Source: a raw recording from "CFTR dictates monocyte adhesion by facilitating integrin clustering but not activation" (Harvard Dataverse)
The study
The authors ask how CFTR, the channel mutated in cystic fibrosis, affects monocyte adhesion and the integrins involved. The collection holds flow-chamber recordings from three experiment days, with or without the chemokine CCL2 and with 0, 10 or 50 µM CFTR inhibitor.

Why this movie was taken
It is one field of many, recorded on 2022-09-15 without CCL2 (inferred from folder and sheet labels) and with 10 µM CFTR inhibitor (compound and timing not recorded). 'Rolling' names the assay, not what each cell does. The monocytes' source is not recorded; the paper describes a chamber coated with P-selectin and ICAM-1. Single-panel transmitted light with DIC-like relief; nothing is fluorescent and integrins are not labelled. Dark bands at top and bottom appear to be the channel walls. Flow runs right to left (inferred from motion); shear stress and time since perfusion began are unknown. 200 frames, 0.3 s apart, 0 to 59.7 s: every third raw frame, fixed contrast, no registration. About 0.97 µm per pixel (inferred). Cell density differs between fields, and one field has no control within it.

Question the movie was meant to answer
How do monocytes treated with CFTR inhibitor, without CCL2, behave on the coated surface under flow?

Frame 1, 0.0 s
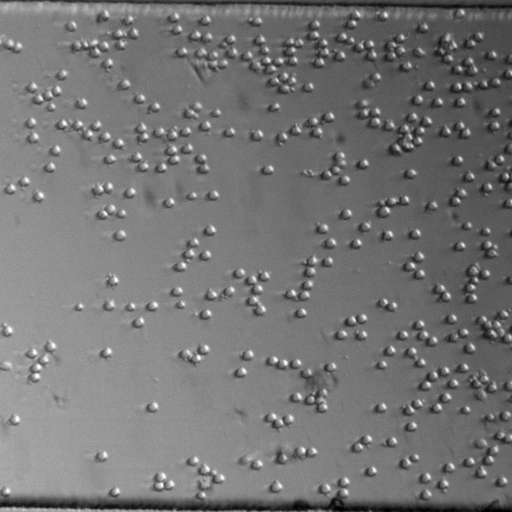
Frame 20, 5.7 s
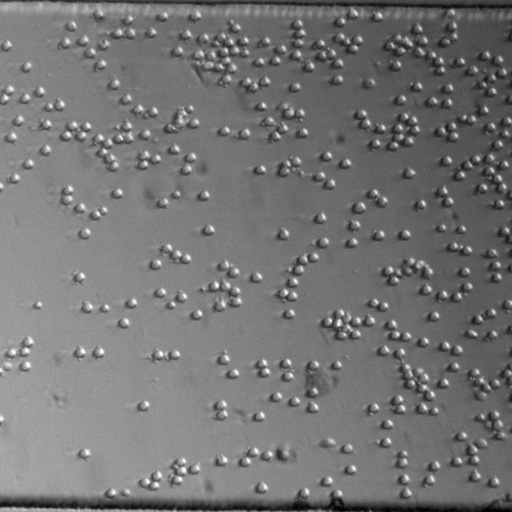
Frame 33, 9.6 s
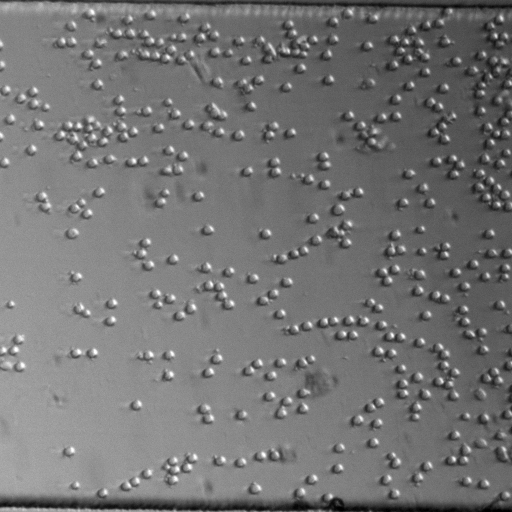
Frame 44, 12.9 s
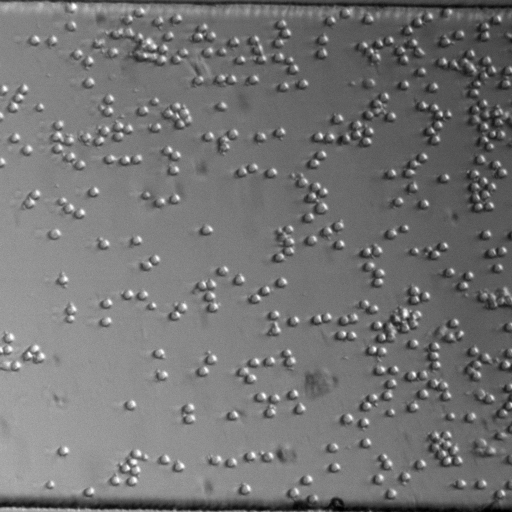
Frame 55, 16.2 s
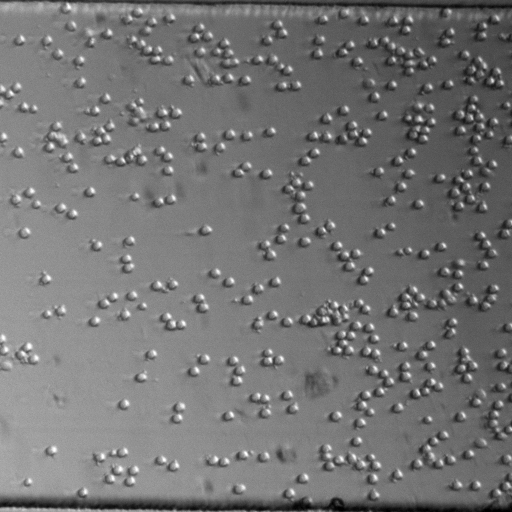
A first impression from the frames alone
Monocyte piles move by stick-slip avalanches while single cells beside them roll steadily. Seen: stacked groups nearly stall, blur, lurch tens of µm in under a second, flatten, stall again and can restack; a flattened layer slides again after more cells run onto it. Isolated cells nearby mostly keep to about 0.5-5 µm/s. Established: selectin bonds are short-lived and load-dependent. Inference: failure may depend on the ratio of drag-adding cells to floor-bonded cells, so the pile acts as a load-sharing adhesive unit with a release threshold. One pile stayed stacked yet crept at only about 5 µm/s, so stacking alone is not enough. Crowding could then bias any rolling or adhesion score in this assay.

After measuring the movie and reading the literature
Heaped rolling monocytes stall, lurch and re-pile
White blood cells heaped on a sticky surface under flow stall and then lurch about 20 micrometres, leaving some cells behind and piling onto others, and floor cells next to heaped-looking or newly arrived neighbours leave their place more often than those in flat groups, although cells covering one another may cause part of that difference.

Not run, for lack of calls: blind scoring of covered cells, matching on image quality, cell height, changed shear and bond blocking. One control came out against a clean reading: isolated cells that match the template poorly, with nothing stacked on them, also leave more often (main 13/642 against 107/22,915; higher in 5 of 6 movies).

What is seen is firm. In the main movie two heaps were followed frame by frame. One stalls, blurs at frame 58 and lies about 20 um downstream at frame 59, leaving two cells behind. The other lurches, restacks on floor cells, splits, lies flat at frames 162-167, takes on new cells and moves again. Three chosen fronts average 21-26 um/s. Isolated cells creep at 2.3 um/s, a mean that leaves out their own jumps. Stage drift is excluded, and releases in this movie are not field-wide.

Which cells leave next? Among main-movie floor cells, 48/6,935 in flat contact left per 0.3 s, 33/692 beside two or more low-match, heaped-looking neighbours, and 10/250 with a newcomer upstream. Loss per cell in stalled 4-6-cell clusters rises with the low-match share in 6 of 6 movies. The combined ratio is above 1 in 6 of 6 and excludes 1 in 5 of 6. It is also present without inhibitor. But newcomers with no low-match neighbour have a mixed effect, NA10_f1 is weak, NA0_f1 has a flow-pulse signature, and flat contact itself raises loss 1.2- to 2.5-fold.

The heap is rarely a unit: half or more of a fully stalled cluster of seven or more left in about 13 of 4,106 steps over six movies, a count that omits heaps already moving. Simultaneous losses of three or more do not exceed the null maximum in main. Group jumps are not longer than lone ones.

My reading, untested as a cause, is a relay: poorly bonded upper or arriving cells are swept off, pile onto floor-bound cells and stall when enough touch the floor.

Could the data handling make this? Frames are every third raw frame, so a fast glide within 0.3-0.6 s would look like one jump, and its blur is exposure or defocus; stalls of 1.5 s and shed cells cannot come from that. There is no averaging over time. Transmitted light projects the heap, so stacking is overlap, not height, and covering can mimic loss (one case).

The source paper could not be opened. Nearest opened is PMC4928115, micro-jumps of single neutrophils on tether rupture. What is left as new is the heap's shedding and re-piling, a modest extension. Bias in rolling scores is possible but was not measured.

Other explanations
1. Occlusion or detection bias makes much of the release contrast. For: isolated low-match control (5 of 6 movies); at least one sampled loss was only covered (f180-182, x479 y143). The 14 samples were looked at, not blind-scored; many isolated 'losses' in the older measure were small steps or flicker. Against: lurches and fronts are visible by eye. About 0.2 as the main source of the contrast; it does not remove the observation.
2. Load-sharing adhesive unit with a threshold (first reader). For: dependence on low-match fraction; more paired losses than the null. Against: whole-cluster release about 13 of 4,106; heaps split; no threshold, drag or bond measured. About 0.1.
3. Transient or durable cell-cell adhesion. Against durable: heaps flatten and separate. Transient is untested. About 0.08.
4. Flow pulses. Against in main: Fano 0.99, top-bottom r -0.13, r with speed 0.06. NA0_f1 has a pulse signature (Fano 2.08, r 0.31, r 0.58), so its ratio is weaker evidence. About 0.02.

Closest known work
Nearest opened: PMC4928115 (keyword passages). Same: cells on P-selectin jump forward when a load-bearing attachment (tether) breaks. Differs: single neutrophils at 10 dyn/cm2, tethers imaged. Left as new, if it holds: heaps that lurch, shed and re-pile, and more release beside heaped-looking neighbours.
PMC13685610 (opened, keyword passages): same group's line of work on actin cortex and adhesion; no collective rolling in those passages.
Abstract openings only: PMC5437312 (leukocyte L-selectin/PSGL-1 bonds), PMC7013535 (catch-bond adhesion model under shear), PMC10556047 (stick-slip friction of solids).
Recalled, unopened leads: secondary tethering, leukocyte-leukocyte collisions, multiparticle adhesive dynamics; my searches did not return those papers, so absence in print is not shown.

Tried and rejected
Nearest-neighbour loss with a 5 px gate mixed small jerks and flicker with releases, so image matching replaced it. In it, three or more settled neighbours with no low-match or new neighbour did not raise loss in main (9/1,274 against 1.04% isolated), and low-match plus newcomer was lower than low-match alone in main, NA0_f2 and NA50. Scripts that failed: a check (missing module), a check (no output). Flow pulses: negative in main, positive in NA0_f1. Longer jumps from heaps: not found; jump pairing may join different cells. Multi-cell losses in NA50 (11 against 5.95, null maximum 14) are not above chance. Event-size and waiting-time laws: not tested.

